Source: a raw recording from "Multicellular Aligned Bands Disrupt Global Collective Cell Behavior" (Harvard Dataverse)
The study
The authors confine primary pig aortic valve interstitial cells to microcontact-printed circular collagen islands, nominally 400 µm across, on polyacrylamide gels of about 20 kPa, and follow how the cell groups organise. The deposits also hold time-lapses and calcium-depletion experiments.

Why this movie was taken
It is one of several untreated islands imaged about daily, to follow the same island over days of culture in standard medium (DMEM, 10% FBS). The cell type is inferred from the paper; the files are unlabelled. Grey is 10x phase contrast, about 1 µm per pixel (inferred); there is no fluorescent channel. A caspase dye was reportedly added before imaging but is not shown, and medium was reportedly changed every 48 h. There are four frames: culture day 1 (0 h, about 24 h after seeding), day 2 (27.5 h), day 3 (50.8 h) and day 4 (80.1 h). Single cells cannot be followed between frames. The island was relocated and cropped at each visit, so position, focus and contrast vary. Background was evened out and one fixed contrast applied. In this series, N-1 and N-2 are two islands from one camera field, not two dishes.

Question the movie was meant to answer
How do cell coverage, shape and arrangement on a confined island compare from day to day?

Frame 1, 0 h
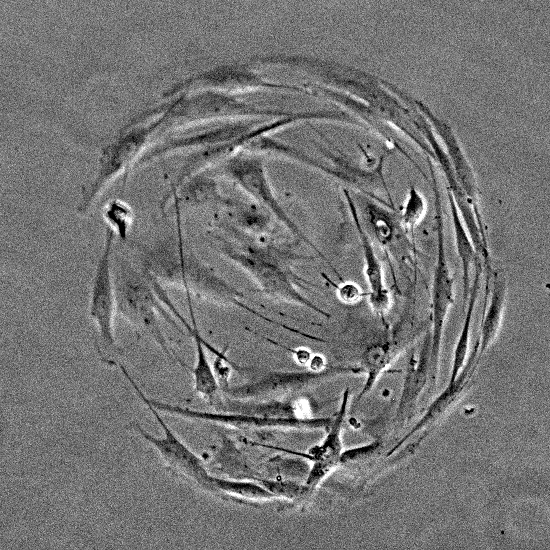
Aortic valve interstitial cells, the fibroblast-like cells that maintain valve matrix, are confined here to a disc of collagen on a soft polyacrylamide gel. Their integrins grip the collagen but find almost nothing to hold on the bare gel, so the pattern edge becomes a boundary they cannot easily cross. In culture, such cells often become contractile and myofibroblast-like; their actomyosin pulls on the gel and on neighbours, and the edge and crowding can steer which way they stretch. The daily visits ask how coverage, shape and arrangement change under that confinement.

About a day after seeding, the cells have attached and spread, and the gel outside is essentially empty, so confinement holds. Order is strongest at the rim: spindle cells lie along the top and right margins, several deep, bending with the curve, while only a few line the left edge. Inside, thin, broadly spread cells and long, fine processes run in several directions with open substrate between them, so these cells have room; averaged together they share only a loose lean from upper left to lower right (alignment about 0.55, where 1 is perfect). A few rounded, bright cells, including an adjacent pair, are loosely attached, dividing or dying; a single still cannot distinguish these. Contractile state and force are not visible in phase contrast.

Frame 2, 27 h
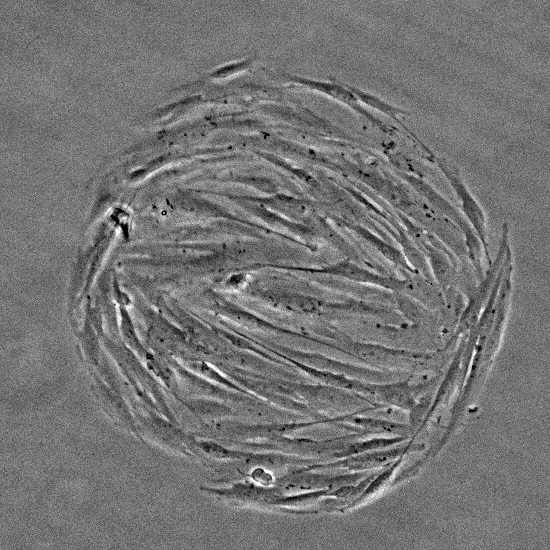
The valve interstitial cells have filled the island and become a crowded sheet with shared order. The open substrate in the interior is nearly gone, and narrow, elongated cells now lie side by side where thin, spread cells pointed in several directions. Division in serum probably supplied most of the new cells, with further spreading closing gaps, but two daily stills cannot show which contributed more. The bare gel is still empty, so confinement holds.

Crowded spindle cells tend to align with neighbours, because each leaves the next little room to lie crosswise. The interior cells run mostly from one side to the other, while rim cells follow the curve, now along the left edge too. The two patterns conflict at the left and right sides, where cells fan out or meet at steep angles; these resemble the orientation defects known in other confined spindle-cell layers. Fewer cells are rounded; one bright, two-lobed body near the bottom could be dividing or dying.

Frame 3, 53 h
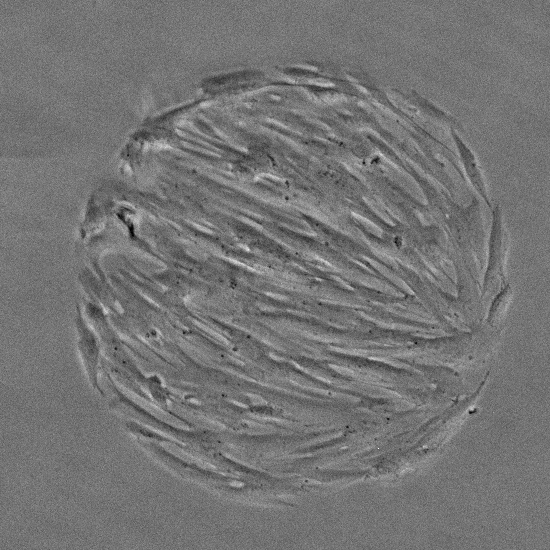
The valve interstitial cells are extending the axis they already shared at 27 h outward, almost to the rim. Alignment in the interior was already high and rises only slightly (about 0.89 to 0.96, where 1 is perfect); the larger change is nearer the edge, where rows that arched under the top margin have given way to straighter, closely packed spindles slanting from upper left to lower right. The interior axis has turned by about 5°, while the line between two dark marks turned only about 1°, so this is not simply a rotated view. Neighbour alignment under crowding, with cells shifting and some probably still dividing, could spread one direction this way; contractile pulling may add to it, but force is not visible here.

The circular edge still cannot fit a single axis. A thin rim band follows the curve, and near the right margin interior cells converge into a sharp fan, an orientation defect that is clearer than before and lies roughly 45 µm nearer the edge. Spindle cells cultured in small discs are known to settle with two such defects (PMC8767198). At the upper left, the cell layer looks notched and blurred; cells may be piling up or lifting, though focus could contribute. The two-lobed body near the bottom is no longer evident, its fate unknown. The surrounding gel remains essentially empty.

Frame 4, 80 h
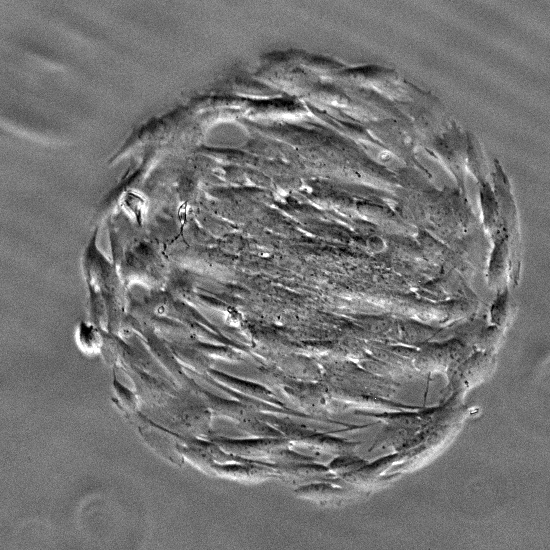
The valve interstitial cells keep a shared axis across the middle, but the sheet is becoming less uniform. The even spindles of 51 h have given way to a dense, granular centre with fine, roughly parallel streaks, while thick, ridged cells follow the curve at the upper left and right, and the band of rim-following cells is broader again. Sharper contrast exaggerates this texture, but layering or deposited matrix could contribute. The central axis is about as well aligned as before but lies 7–9° flatter, although the line between the two dark marks turned about 2° the other way, so cells have probably realigned. The sharp fan near the right margin is no longer distinct.

Smooth-edged clearings now appear near the top, left and bottom and, among the largest, along the right and lower-right margin between the interior and the rim; a thin, straight strand crosses the lower-right one. Contractile cells pulling apart would open taut-edged gaps like these, but local cell loss or very thin cells could look similar. A rounded, bright body at the left edge may be a detaching cell; several small refractile bodies inside could be dying cells or debris. The island remains confined, with no sheet-wide detachment.

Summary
Valve interstitial cells grip a collagen disc through integrins and find little hold on the surrounding gel, so the pattern edge confines them while crowding makes spindle cells align with their neighbours. At 0 h, about a day after seeding, spindles already follow the top and right rim, but thin, spread cells in the interior point several ways across open substrate, with only a loose common lean. By 27 h the cells have filled the island and the interior already shares one axis, with conflicting directions where it meets the left and right rim. By 51 h that axis reaches almost to the edge, leaving a thin curved rim band and a sharp fan near the right margin. By 80 h the central axis persists, somewhat flatter, but the sheet is uneven: the centre is dense and granular, thick ridged cells follow parts of a broader rim band, and smooth-edged clearings have appeared. The cells remain essentially confined throughout. Division, spreading and contractility probably drive these changes, but daily stills cannot separate them.

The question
The movie answers this partly. Coverage becomes nearly complete between 0 and 27 h (featureless substrate in the central part falls from roughly 15% to about 2%), stays so at 51 h, and is interrupted by local clearings at 80 h. Cells change from broadly spread or isolated spindles at 0 h to packed, narrow spindles at 27 and 51 h; by 80 h outlines in the centre are hard to resolve. Most of the ordering happens in the first interval: interior alignment (1 is perfect) is about 0.55 at 0 h, 0.89 at 27 h, 0.96 at 51 h and 0.94 at 80 h. After 27 h the change is mainly in how far the axis reaches toward the rim, outward by 51 h and partly back by 80 h. The sequence is clear for this island. Cell number, division, death and force cannot be read, focus and contrast vary between visits, and one island cannot show what is typical.

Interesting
First, an orientation defect lies beside the dark mark at the left edge at 27 h, and the layer is notched and blurred near it at 51 h. A surface flaw or lodged debris might pin a defect there. Confidence is low: a disc of spindle cells normally carries two such defects (PMC8767198), and the right-hand one formed without a comparable mark beside it. Compare defect positions on islands with and without deliberate flaws.

Second, the right-hand defect moves roughly 45 µm toward the edge between 27 and 51 h, as the single axis spreads, then loses its sharp fan by 80 h. The outward shift is clear; whether the defect then moved again or was hidden by layering is not. Hourly imaging with nuclear labels and orientation mapping would separate these.

Third, clearings with smooth edges, largest near the right and lower-right rim, accompany the granular centre and ridged rim at 80 h. Two other islands show a similar centre and rim at that visit, so a flaw peculiar to this island is an unlikely cause, though shared optics may contribute. Tension could be opening gaps while cells pile up elsewhere; valve interstitial cells on printed islands are known to aggregate, with apoptosis (PMC10778193). Confidence is moderate that clearings exist, low on cause; traction microscopy, myosin inhibition, a death marker, and confocal imaging of actin, nuclei and collagen would test tension, cell loss and layering.

